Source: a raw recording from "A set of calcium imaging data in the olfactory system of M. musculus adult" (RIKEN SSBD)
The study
In vivo two-photon GCaMP imaging of the adult mouse olfactory system (sensory neuron cell bodies, their axon terminals in glomeruli, and mitral/tufted cells), comparing activity during nasal airflow and during odors at several dilutions.

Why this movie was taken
It is one of a series on field anterior4 at airflow rates 50, 100, 200 and 300 (probably mL/min), with repeated trials; this is rate 300, trial 4. It films mitral/tufted cell dendrites in olfactory bulb glomeruli of a living mouse. GCaMP (variant not recorded) brightens when calcium rises. Both panels show the same 509 x 509 µm field, 1.99 µm per pixel. Left: fluorescence in gray, fixed contrast, lightly smoothed. Right: dF/F against the mean of 0-9 s (4 µm blur): black no change, red +30%, yellow +80%, white +150% or more, blue -25%, cyan -50%. 104 frames, 0.429 s apart, 3-frame running mean, 0.0-44.2 s of a 45 s recording. Airflow times are not recorded; onset at about 13 s is inferred from sampled trials of the series, and the end is unknown. No motion or bleaching correction; sniffs are not resolved, and fast flicker or banding may be aliasing.

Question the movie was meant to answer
Does calcium in mitral/tufted dendrites change during nasal airflow at this rate and, if so, where, when and in which direction?

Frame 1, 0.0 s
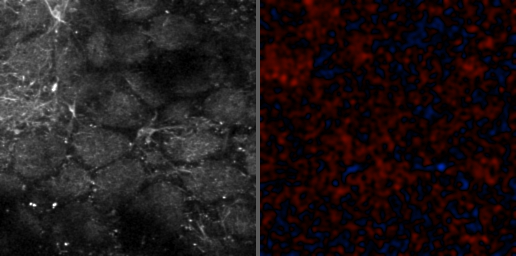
Mitral and tufted cells, the olfactory bulb's output neurons, are at rest here, before the inferred onset of airflow. Their dendritic tufts fill the rounded glomeruli, roughly 100 µm across and packed side by side, where GCaMP shows a fine felt of neurites. The dark seams between them probably hold unlabelled periglomerular cells, glia and vessels. A few bright bodies with branching processes sit at glomerular borders, probably superficial tufted cells, and one side of the field is crossed by brighter fibres, perhaps dendrites running just outside the glomeruli.

In other work, sensory neurons expressing one receptor type converge on each glomerulus and release glutamate onto these tufts, while local interneurons inhibit both the axon terminals and the dendrites. Many sensory neurons also respond to mechanical force, so air alone may drive some glomeruli; inhibition could push others below baseline. The experiment tests whether airflow raises or lowers dendritic calcium, and in which glomeruli.

For now dF/F is a weak mottle of small rises and falls that mostly ignores glomerular outlines, so no glomerulus is clearly active. The slight elevation in the fibre-rich region is too small to separate from spontaneous, breathing-linked activity, noise or early bleaching.

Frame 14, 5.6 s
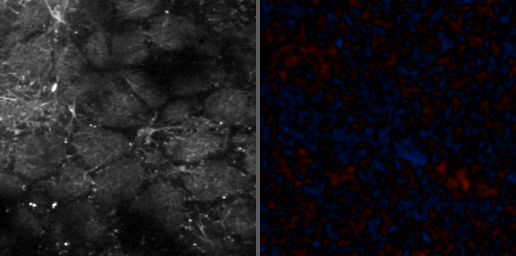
Before any inferred airflow, single glomeruli already drift in dendritic calcium. The glomerulus just beyond the branching tufted cell's fibre-rich neighbour falls slightly below its baseline mean from about 0.9 to 2.6 s, then recovers and sits slightly above it in places by 5.6 s. A smaller glomerulus across the field dips near 2.6 s and is weakly positive later. Because these changes partly follow glomerular outlines, they look more like shared activity among dendrites of one glomerulus than pixel noise, perhaps from fluctuating sensory input or local inhibition, though slight focal shifts remain possible. A dip below the 0–9 s mean need not be active inhibition; it may be a lull in ongoing firing.

The early elevation in the fibre-rich region is gone by 0.9 s, dips, then weakly returns, which argues against bleaching as its main cause. An airflow response must therefore outlast or exceed these weak, seconds-long swings.

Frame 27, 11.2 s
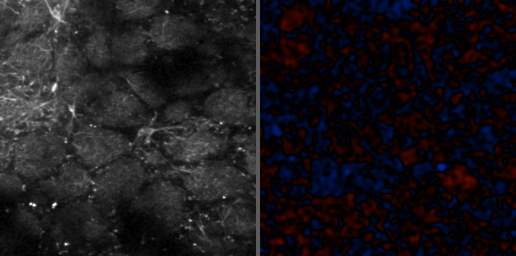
Mitral/tufted dendrites keep fluctuating glomerulus by glomerulus, still before the inferred airflow onset, so this is best read as spontaneous activity. The glomerulus beyond the fibre-rich one is the most restless: its dendritic calcium is raised at 6.4–7.3 s, falls slightly below baseline at 8.6 s, is up again across most of its tuft by 9.4 s, then shrinks to a patch by 11.2 s. A small glomerulus next to the branching tufted cell rises separately, at about 8.6–9.4 s, and is back at baseline by 10.3 s. The small glomerulus across the field instead dips from 9.4 s and remains weakly low.

Separate timing and opposite directions argue against bleaching or one uniform focal shift, and fit independent drive to each glomerulus, probably changing sensory input or tufted-cell bursting shaped by local inhibition. These swings stay mostly below +30%, and slow repeats could still be aliased breathing.

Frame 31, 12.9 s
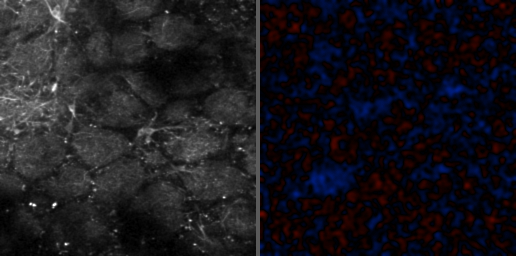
Calcium in the mitral/tufted dendrites is now drifting slightly downward in a few glomeruli, right at the inferred airflow onset, and no glomerulus has switched on. The small glomerulus that began dipping at 9.4 s stays low and deepens from 12.0 s, until the dip fills most of its tuft by 12.9 s, though it reaches only about −7%. Its decline started well before 13 s and does not recur consistently in repeat trials at this flow, so a lull in spontaneous firing or local inhibition is likelier than airflow. Weaker dips, near −5%, appear in part of the glomerulus upstream of the branching tufted cell and in the dim tissue near the dark, probably vessel-shaded zone, where low baseline fluorescence makes dF/F less reliable.

The restless glomerulus loses its last raised patch between 11.6 and 12.9 s, ending another spontaneous episode. Whether these dips persist or spread will separate airflow-driven suppression from ongoing drift.

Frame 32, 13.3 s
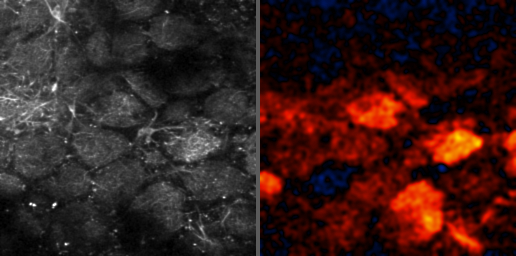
Several glomeruli have abruptly switched on, probably because airflow is driving their sensory neurons to release glutamate onto the mitral/tufted dendrites. The tuft beside the branching tufted cell rises most, to about +55–65%. The upstream tuft, which was partly dipping at 12.9 s, and a larger one across the field reach roughly +35–45%, and two at the field edges also rise. Sharp glomerular borders fit shared receptor input, with weaker calcium rises in many neighbours. The hotter subregion in the large tuft may reflect particular dendrites or uneven input.

This step is faster, larger and more synchronous than the spontaneous swings, and it comes in the same frame in repeat trials at this flow, so it is locked to the stimulus. The small suppressed glomerulus stays low, so the response is selective; lateral inhibition could help hold it there, but its dip came first.

Glomeruli beyond the dark zone look unchanged, but line scanning probably passed them before onset, and frame averaging probably understates the initial rise.

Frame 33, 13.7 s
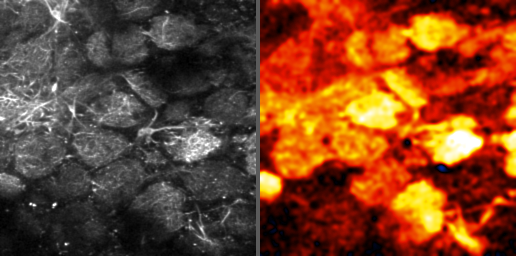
Airflow-linked excitation now involves most of the mitral/tufted dendrites in the field, at very different strengths. Calcium in the tuft beside the branching tufted cell exceeds +150% at its core, the upstream tuft passes +100%, and the large one across the field reaches about +80–100%. The fibre-rich region and its neighbours join at roughly +50–80%, as do processes near the far edge, so some dendrites outside the tufts may be active too.

Glomeruli beyond the dark zone go from baseline to about +50–90% in one frame. This supports scan timing rather than a truly slower response. Because of averaging, the apparent doubling elsewhere may be one abrupt step.

The small suppressed glomerulus returns only to about baseline, and several nearby areas stay weak. It may receive little mechanical drive or excitation balanced by inhibition; scattered light from active neighbours could also mask a remaining dip. Broad but graded recruitment fits receptor-specific mechanosensitivity, though residual odour in the air is possible.

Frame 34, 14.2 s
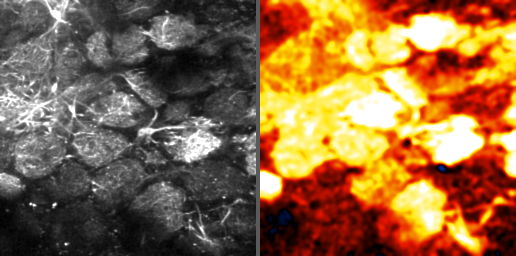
Airflow-linked excitation is still building in most mitral/tufted dendrites. Calcium now exceeds the +150% display limit across most of the tuft beside the branching tufted cell, the upstream tuft and the glomerulus beyond the dark zone. The fibre-rich region and its neighbours reach about +100–130%. Much of this climb is the running average catching up with an abrupt onset: the large tuft across the field, among the first to rise, gains roughly equal thirds over three frames to reach about +120%, as a single step would.

The branching tufted cell's body and the dendrites leaving it also rise to about +100–150%. Calcium entry is therefore not confined to the tuft, probably because strong glutamate input makes the cell fire and spikes spread through its dendrites.

Selectivity persists: the small previously suppressed glomerulus is only weakly positive, and some neighbours remain below about +30%. Their weak input, local inhibition or both could explain this. The tiny negative spot bordering the brightest tuft is a small bright body that has been slightly below baseline since about 11 s, so it is not new, airflow-evoked suppression.

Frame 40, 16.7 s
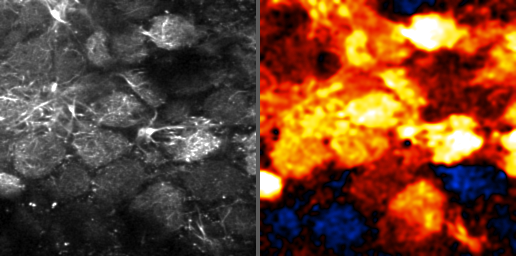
Airflow-linked excitation peaks near 14.6 s and then decays, while suppression emerges in other glomeruli. Calcium in the fibre-rich region and its neighbours falls from above +120% to about +40–60%, and some weaker tufts approach baseline. The branching tufted cell's tuft stays near +145% and the upstream tuft falls only to about +110%, so adaptation is uneven. Sensory adaptation, transmitter depletion or presynaptic inhibition could each cause the decline.

The glomerulus bordering the brightest tuft goes from weakly positive, about +15% at 14.2 s, to baseline at 15.0 s and about −10% by 16.7 s, with cores near −15%. Its edge and interior fall almost together. This is the tuft that was most restless before airflow, so it has ongoing activity to lose. Two dim glomeruli and one at the field edge also dip, by about 5–10%. The lag fits lateral inhibition by interneurons driven by active glomeruli, though loss of tonic sensory input is possible, and scattered light from the bright neighbour may have contributed to the early rise.

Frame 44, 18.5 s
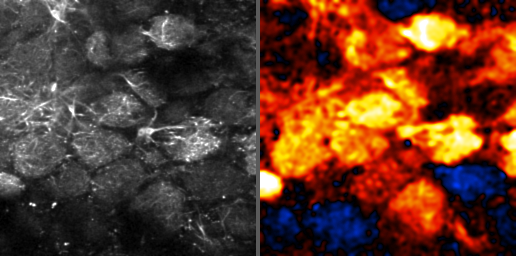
Airflow-linked excitation is settling into a slow, uneven decline, while suppression persists and deepens slightly. Calcium in the branching tufted cell's tuft and in the bright glomerulus beyond the dark zone slips from above +150% to mostly +90–130%. The upstream tuft drops early, by 17.2 s, then holds near +100%. The large glomerulus below the fibre-rich region instead recovers slightly at 17.6 s and stays near +60–80%, and a weak neighbour gains a little by 18.5 s, so one shared decay or bleaching cannot explain everything.

Responses this strong about 5 s after the inferred onset outlast the decay of typical GCaMP variants. Sensory drive therefore probably continues, with partial adaptation.

The glomerulus bordering the brightest tuft reaches about −14%, and the dim suppressed glomeruli fill in to about −8 to −10%. Two weakly excited glomeruli above the fibre-rich region sink to baseline, with negative patches just below it. Sustained lateral inhibition could outlast their waning input, but reduced tonic input alone would look similar.

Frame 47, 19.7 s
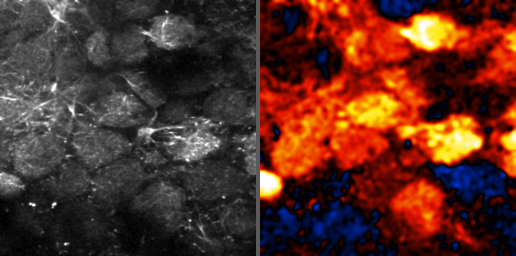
Airflow-linked excitation is fading faster in the moderately driven glomeruli than in the strongest ones. Dendritic calcium in the large glomerulus below the fibre-rich region drops from about +70–80% to +50%, and its neighbour from about +60% to +35%, mostly by 19.3 s, ending the plateau I described at 18.5 s. The upstream tuft slips below +100%, and a weakly excited glomerulus loses about half its rise. By contrast, the glomerulus beyond the dark zone and the branching tufted cell's tuft decline little.

This near-synchronous fall suggests a shared drop in sensory drive or stronger inhibition, with strong input sustaining the brightest tufts. Display clipping and near-saturated GCaMP could also hide some of their decline.

Suppression is not growing in step. The glomerulus beside the brightest tuft eases slightly, to about −11%, and the dim glomeruli to about −6%, while the one at the field edge stays near −10%. A bordering weak tuft loses its small remaining rise, with a few patches below baseline. Lateral inhibition or lost tonic input could explain this persistence.

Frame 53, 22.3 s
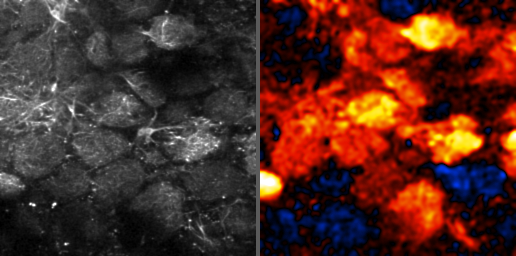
Airflow-linked excitation is now fading in the strongest glomeruli, while some moderately driven ones dip and recover together. In the branching tufted cell's tuft, the core slips from about +130% to near +100%. The cell body and proximal dendrites dim as well, so the cell is probably firing less as tuft input weakens. The glomerulus beyond the dark zone loses its clipped core by about 21.9 s, so its resilience at 19.7 s looks more like a delay, perhaps partly hidden by clipping or near-saturated GCaMP.

The large tuft across the field, the upstream tuft and the weak tuft between them share a dip at 20.2–20.6 s and a partial recovery by about 21.5–21.9 s, when the upstream tuft is back from about +65% to +80%. The upstream swing has the same timing in repeat trials at this flow, so it is locked to the stimulus rather than to free-running breathing; slow feedback inhibition, a change in flow or aliased airflow pulses could produce it.

The glomerulus beside the brightest tuft stays suppressed, near −10%, although its neighbour fades, so any lateral inhibition does not track that one tuft closely; lost tonic input still fits.

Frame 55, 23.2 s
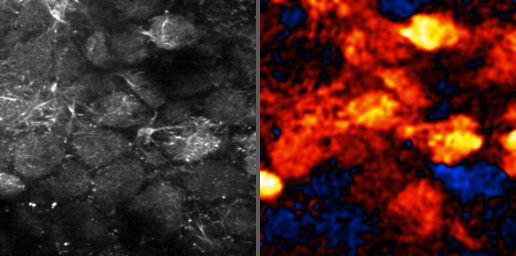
Airflow-linked excitation eases again, mainly in moderately driven glomeruli. Dendritic calcium in the neighbour of the large glomerulus below the fibre-rich region falls from about +30% to +16%. The large tuft across the field loses its recent recovery, dropping from about +44% to +28%, and the upstream tuft slips from about +74% to +60%. The tufted cell's tuft dims only slightly while its cell body roughly holds, and the glomerulus beyond the dark zone keeps or slightly regains its bright core.

This resembles the earlier dips near 19.3 and 20.4 s, so a slow shared modulation of sensory drive or inhibition probably overlies glomerulus-specific adaptation; aliased airflow or breathing cycles could also produce it.

The glomerulus beside the brightest tuft becomes more evenly suppressed, near −13% with cores around −18%, as neighbouring excitation wanes. Stronger inhibition or a common loss of sensory input could explain both.

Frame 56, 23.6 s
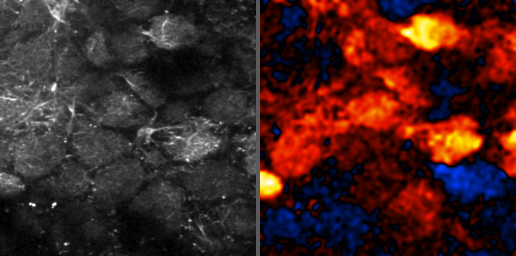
The decline now steepens and spreads, so glutamate drive onto the mitral/tufted dendrites is probably starting to fall away. Dendritic calcium in the upstream tuft drops from about +60% to +40% across its whole width, the large tuft across the field falls from about +28% to +18%, and the weak tufts between them approach baseline. Repeat trials at this flow begin their main fall in this same frame, about 10 s after the response began, so the end of airflow is likelier than a breathing-linked dip, although the running average blurs its exact start.

The strongest tufts lose proportionally less: the branching tufted cell's tuft and the glomerulus beyond the dark zone dim by about 15%, and the large glomerulus below the fibre-rich region nearly holds. Near-saturated GCaMP or stronger sensory input could explain this.

The glomerulus beside the brightest tuft stays suppressed near −15%, but one dim suppressed glomerulus becomes patchier, hinting that suppression is not deepening everywhere as excitation wanes.

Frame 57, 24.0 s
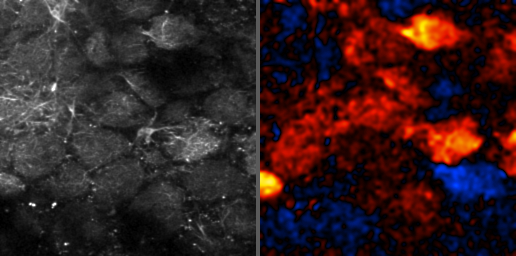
Airflow-linked excitation is now collapsing across the whole field, so the shared sensory drive to the mitral/tufted dendrites has probably fallen sharply or stopped. Calcium in the upstream tuft drops from about +40% to +20%, and the large glomerulus below the fibre-rich region, which nearly held at 23.6 s, falls as well. The strongest tufts no longer resist: the core of the branching tufted cell's tuft goes from about +80% to +55–60%, and the glomerulus beyond the dark zone loses its brightest core.

Losing a third to a half in one frame in most tufts fits indicator decay after input is lost better than slow, glomerulus-specific adaptation, so the fall that steepened at 23.6 s is probably the end of airflow.

Suppression has not relaxed: the glomerulus beside the brightest tuft is at its lowest so far, about −16% with cores near −20%, and dips widen above the fibre-rich region. Lingering inhibition or lost tonic input could explain this.

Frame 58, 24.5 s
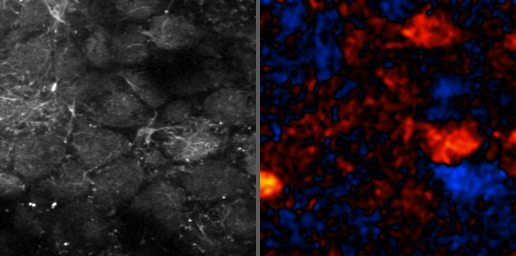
Mitral/tufted dendrites continue to lose calcium across the field, most simply because sensory glutamate input has stopped and the cells and GCaMP are relaxing. The core of the glomerulus beyond the dark zone, long one of the most persistent, falls from about +70% to +30%. The branching tufted cell's tuft drops from about +55% to +40%, while the upstream tuft and the large glomerulus below the fibre-rich region fall to about +5–10%. The main fall began about 10 s after the inferred onset and has now run through several frames without rebound, which favours the end of airflow over a breathing-linked dip. A small edge glomerulus keeps the highest calcium, near +60%.

Suppression is separating from excitation. The glomerulus beside the brightest tuft stays near −16%, and the dips above the fibre-rich region fill in and join, perhaps because waning excitation unmasks lingering inhibition, or because ongoing firing has paused. The dim suppressed glomeruli across the field are nearly back at baseline, so they are recovering first.

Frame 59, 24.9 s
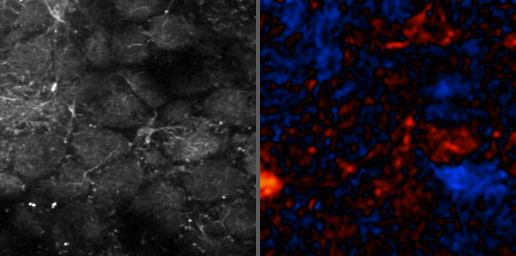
Calcium in the mitral/tufted dendrites keeps relaxing toward baseline without rebound in the driven tufts, supporting loss of sensory drive near 23.6 s. The last strong tufts decay together: the glomerulus beyond the dark zone falls from about +30% to a patchy +5–15%, and the core of the branching tufted cell's tuft from about +40% to +20%. The small edge glomerulus also declines but stays near +45–50%.

The residue is now partly in individual processes. A thin dendrite beside the glomerulus beyond the dark zone, a strand within the tufted cell's tuft, the outer dendrite of that cell and a small body tucked beside it stand out while surrounding neuropil fades. The small body is brightening although the tufted cell's own body keeps dimming, so passive clearance alone does not explain it.

Below-baseline calcium persists unevenly. The glomerulus beside the brightest tuft stays near −15%, and weak dips of about −8 to −10% widen above the fibre-rich region and near the dark zone. The dim suppressed glomeruli instead cross just above baseline. Lingering inhibition or a pause in tonic firing both fit the remaining dips.

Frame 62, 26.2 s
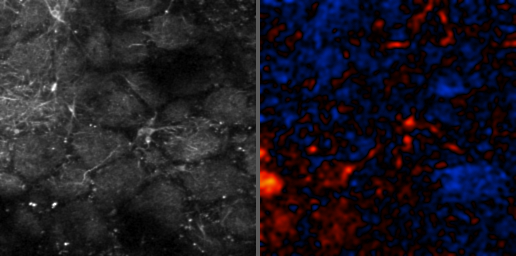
The tufts have nearly finished relaxing from the airflow response, leaving calcium mostly in a few individual cells. The branching tufted cell's tuft and its body are both near baseline by 25.3 s, but a small body tucked beside that cell brightens to about +25%, and the tufted cell's outer dendrite stays raised. A long, thin process running from beside the small body into another glomerulus also brightens, to about +20%, which passive decay would not produce. Static bright specks change little and sideways drift is below 1 µm, and the small body brightens at this time in repeat trials too, so firing released when airflow stops is plausible, although a small focal shift at offset is not excluded.

New, weak excitation appears around that process's far end, near +8%, and in the dim glomeruli near the edge glomerulus, near +7–13%, while the edge glomerulus itself holds near +45% with a brighter core. Released inhibition, rebound or returning spontaneous input could explain this.

The glomerulus beside the formerly brightest tuft stays suppressed but eases toward about −10% by 26.2 s. Weak dips elsewhere persist, so output may still be inhibited or paused there.

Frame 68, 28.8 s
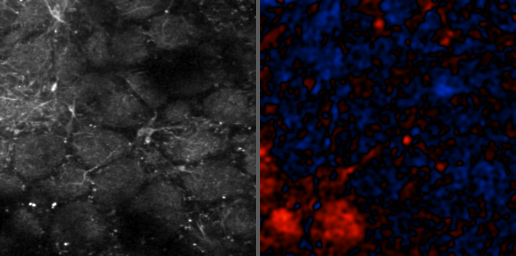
Two dim glomeruli next to the edge glomerulus are building a late excitation of their own, several seconds after sensory drive probably ended. Dendritic calcium climbs gradually across their tufts, from about +7–13% to +19–25%, and follows their outlines, while the edge glomerulus falls from about +45% to +13%. Passive decay or a field-wide focal shift would not produce this opposite timing. These glomeruli dipped to about −7 to −11% during airflow, and the same late rise follows offset in repeat trials at this flow, so post-inhibitory rebound or a delayed off-response is likelier than chance spontaneous input.

The long process stays raised near +20%, forming a nearly continuous strand toward the small body beside the branching tufted cell by 27.0–27.5 s. That body peaks near +33% at about 28 s and both are fading by 28.8 s. This fits a burst of firing after airflow that then wanes.

The glomerulus beside the formerly brightest tuft holds near −10% until about 27.5 s, then eases to about −5%, so its inhibition or firing pause is lifting. A small patch bordering the dark zone remains suppressed near −10%, so recovery is local.

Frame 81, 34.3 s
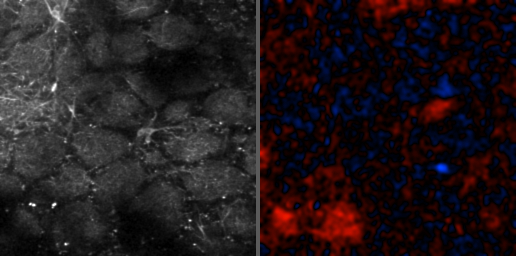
Most of the bulb output network is returning to irregular, glomerulus-by-glomerulus activity, while the two late-excited dim glomeruli hold their calcium. Their tufts stay near +20–25% until about 33.5 s and ease only slightly by 34.3 s. Excitation this sustained is unlikely to be residual GCaMP decay, and its return after offset in repeat trials fits a prolonged off-response or rebound better than chance activity.

The long-suppressed glomerulus beside the formerly brightest tuft crosses baseline near 30 s and peaks weakly near +9% at about 32 s, consistent with inhibition lifting or firing resuming. Separate rises follow in the small tuft below the branching cell, near 32.6 s, then in the small tuft beside that cell and one at the edge by 34.3 s, resembling pre-airflow activity. The patch bordering the dark zone stays low.

The glomerulus at the long process's end rises to about +10–13% by 29.6–30 s, then fades. The process, the small body beside the tufted cell and another bright body bordering the suppressed glomerulus all dim together between about 28.8 and 31 s. Shared firing that stops would do this, but a small focal shift could too, so I cannot separate them.

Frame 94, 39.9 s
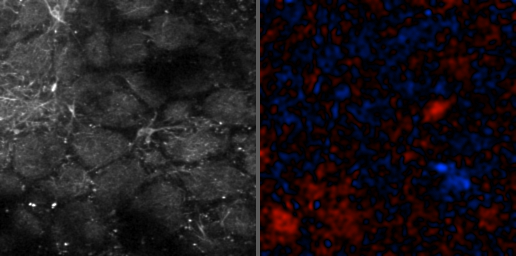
The olfactory bulb's output network keeps up weak, locally independent activity while the late excitation winds down. Of the two late-excited dim glomeruli, the larger fades from about +18% at 36 s to +8%, while dendrites in the smaller one still hold about +17%. They rose together but decay apart, so different sensory input or local inhibition probably sets each one's duration.

The small tuft beside the branching tufted cell eases to about +8% at 36–37 s, rises to +15% by 37.3–37.8 s, dips to +6% near 39 s and rises again to +18% by 39.9 s, resembling its pre-airflow bursts on a slowly rising level. The upper edge tuft falls to baseline by 39.1 s.

The glomerulus that was suppressed beside the brightest tuft turns from weakly positive at 35.2 s to about −10 to −14% in one patch from 36.9 s onward, while the rest of it stays at baseline. Renewed inhibition or a lull in part of its dendrites fits, but this partial dip lies beside a bright body that fluctuates throughout the recording, so it is weak evidence. No second field-wide response appears.

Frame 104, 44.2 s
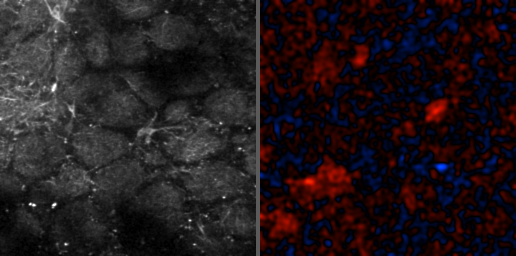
The olfactory bulb's output network ends the recording in weak, locally independent activity, with no second field-wide response. A small, neurite-rich glomerulus bordering the late-excited pair, the same one that dipped just before airflow and rose weakly after it, builds up across its tuft from 41.2 s, reaches about +14% by 42.1 s and holds it to the end, so its dendrites probably receive renewed spontaneous input. The smaller late-excited glomerulus fades slightly, while the small tuft beside the branching tufted cell climbs back to about +20% after a slight dip at 41.2 s. Two tufts near the dark zone rise only at 44.2 s, too late to judge.

The patchy dip beside the negative bright body clears between 41.2 and 42.1 s, but the body stays negative. That separation makes a temporary lull or inhibition more likely than a focal shift.

Overall, airflow probably caused about 10 s of graded excitation in most glomeruli and slower suppression in a few. The late rise of the dim pair returns in repeat trials and probably follows airflow; the other late rises need not depend on it.

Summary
In the olfactory bulb, sensory axons release glutamate onto mitral and tufted dendrites within each glomerulus, and local interneurons inhibit both partners. Until about 13 s, single glomeruli drifted independently, by roughly ±10%. At 13.3 s many tufts switched on abruptly, and by 13.7 s most of the field was excited at glomerulus-specific strengths. The strongest tufts exceeded +150%. Excitation peaked near 14.6 s, then declined unevenly with slow shared swings, consistent with adaptation or growing inhibition under continuing sensory drive. From about 15 s, a weakly excited glomerulus beside the branching tufted cell's tuft fell to about −10 to −15%, and several dim glomeruli dipped by 5–10%. The remaining excitation collapsed across the field from about 23.6 s and was mostly gone by 26 s, probably because airflow ended. Suppression outlasted it, lifting by about 30 s. Two dim glomeruli then held a late excitation of +20–25%, and weak activity returned glomerulus by glomerulus, without a second field-wide response.

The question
Yes for a stimulus-locked change; its link to airflow itself is probable. Dendritic calcium rises in most glomeruli from 13.3–13.7 s, remains strong in the best-driven tufts at 22.3 s, and has largely decayed by 24.9 s. It falls below baseline in a few, most clearly beside the branching tufted cell's tuft at 22.3 and 24.9 s. The three other trials at this flow show the same onset frame, the same fall from 23.6 s and dips in the same glomeruli, which rules out chance drift and makes a stimulus of about 10 s likely. In one trial at rate 50 the initial burst was as strong but had largely gone by about 17 s, so flow may set mainly the sustained phase. There is still no zero-flow control. Mechanical drive cannot be separated from residual odour or altered breathing, or active inhibition from lost tonic input. In other work, airflow excites sensory axons in about half of glomeruli, to different degrees (PMC13116878).

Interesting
1. Suppression follows excitation and outlasts it. The glomerulus beside the strongly driven tuft, the most restless one before airflow, rises weakly, then stays low until about 29 s, and it dips in the repeat trials too. This could be lateral inhibition or a pause in its ongoing firing. I am confident of the timing, not of the cause. Test: block GABA receptors locally while imaging sensory terminals and dendrites together.

2. Two dim glomeruli near the edge, at about −6% at 22.3 s, are raised from about 25 s and peak near +25% at about 29–30 s. The same rise follows offset in the other three trials at this flow and in one at rate 200, but not in the one at rate 50. This could be rebound or an off-response; chance spontaneous input is unlikely. The later rise of the neurite-rich glomerulus, to about +14% at the end, may be spontaneous. Test: vary airflow duration, with no-flow controls, and ask whether the rise tracks offset.

3. A small body beside the branching tufted cell and a long thin process brighten from 24.9 to about 28 s as tufts fade. The body brightens at that time in repeat trials, while static specks stay steady, so release of cell-specific firing after airflow is plausible. Confidence is moderate because a focal shift locked to offset would look similar. Test: repeat with a calcium-insensitive second fluorophore, fast volumetric imaging and sparse labelling.

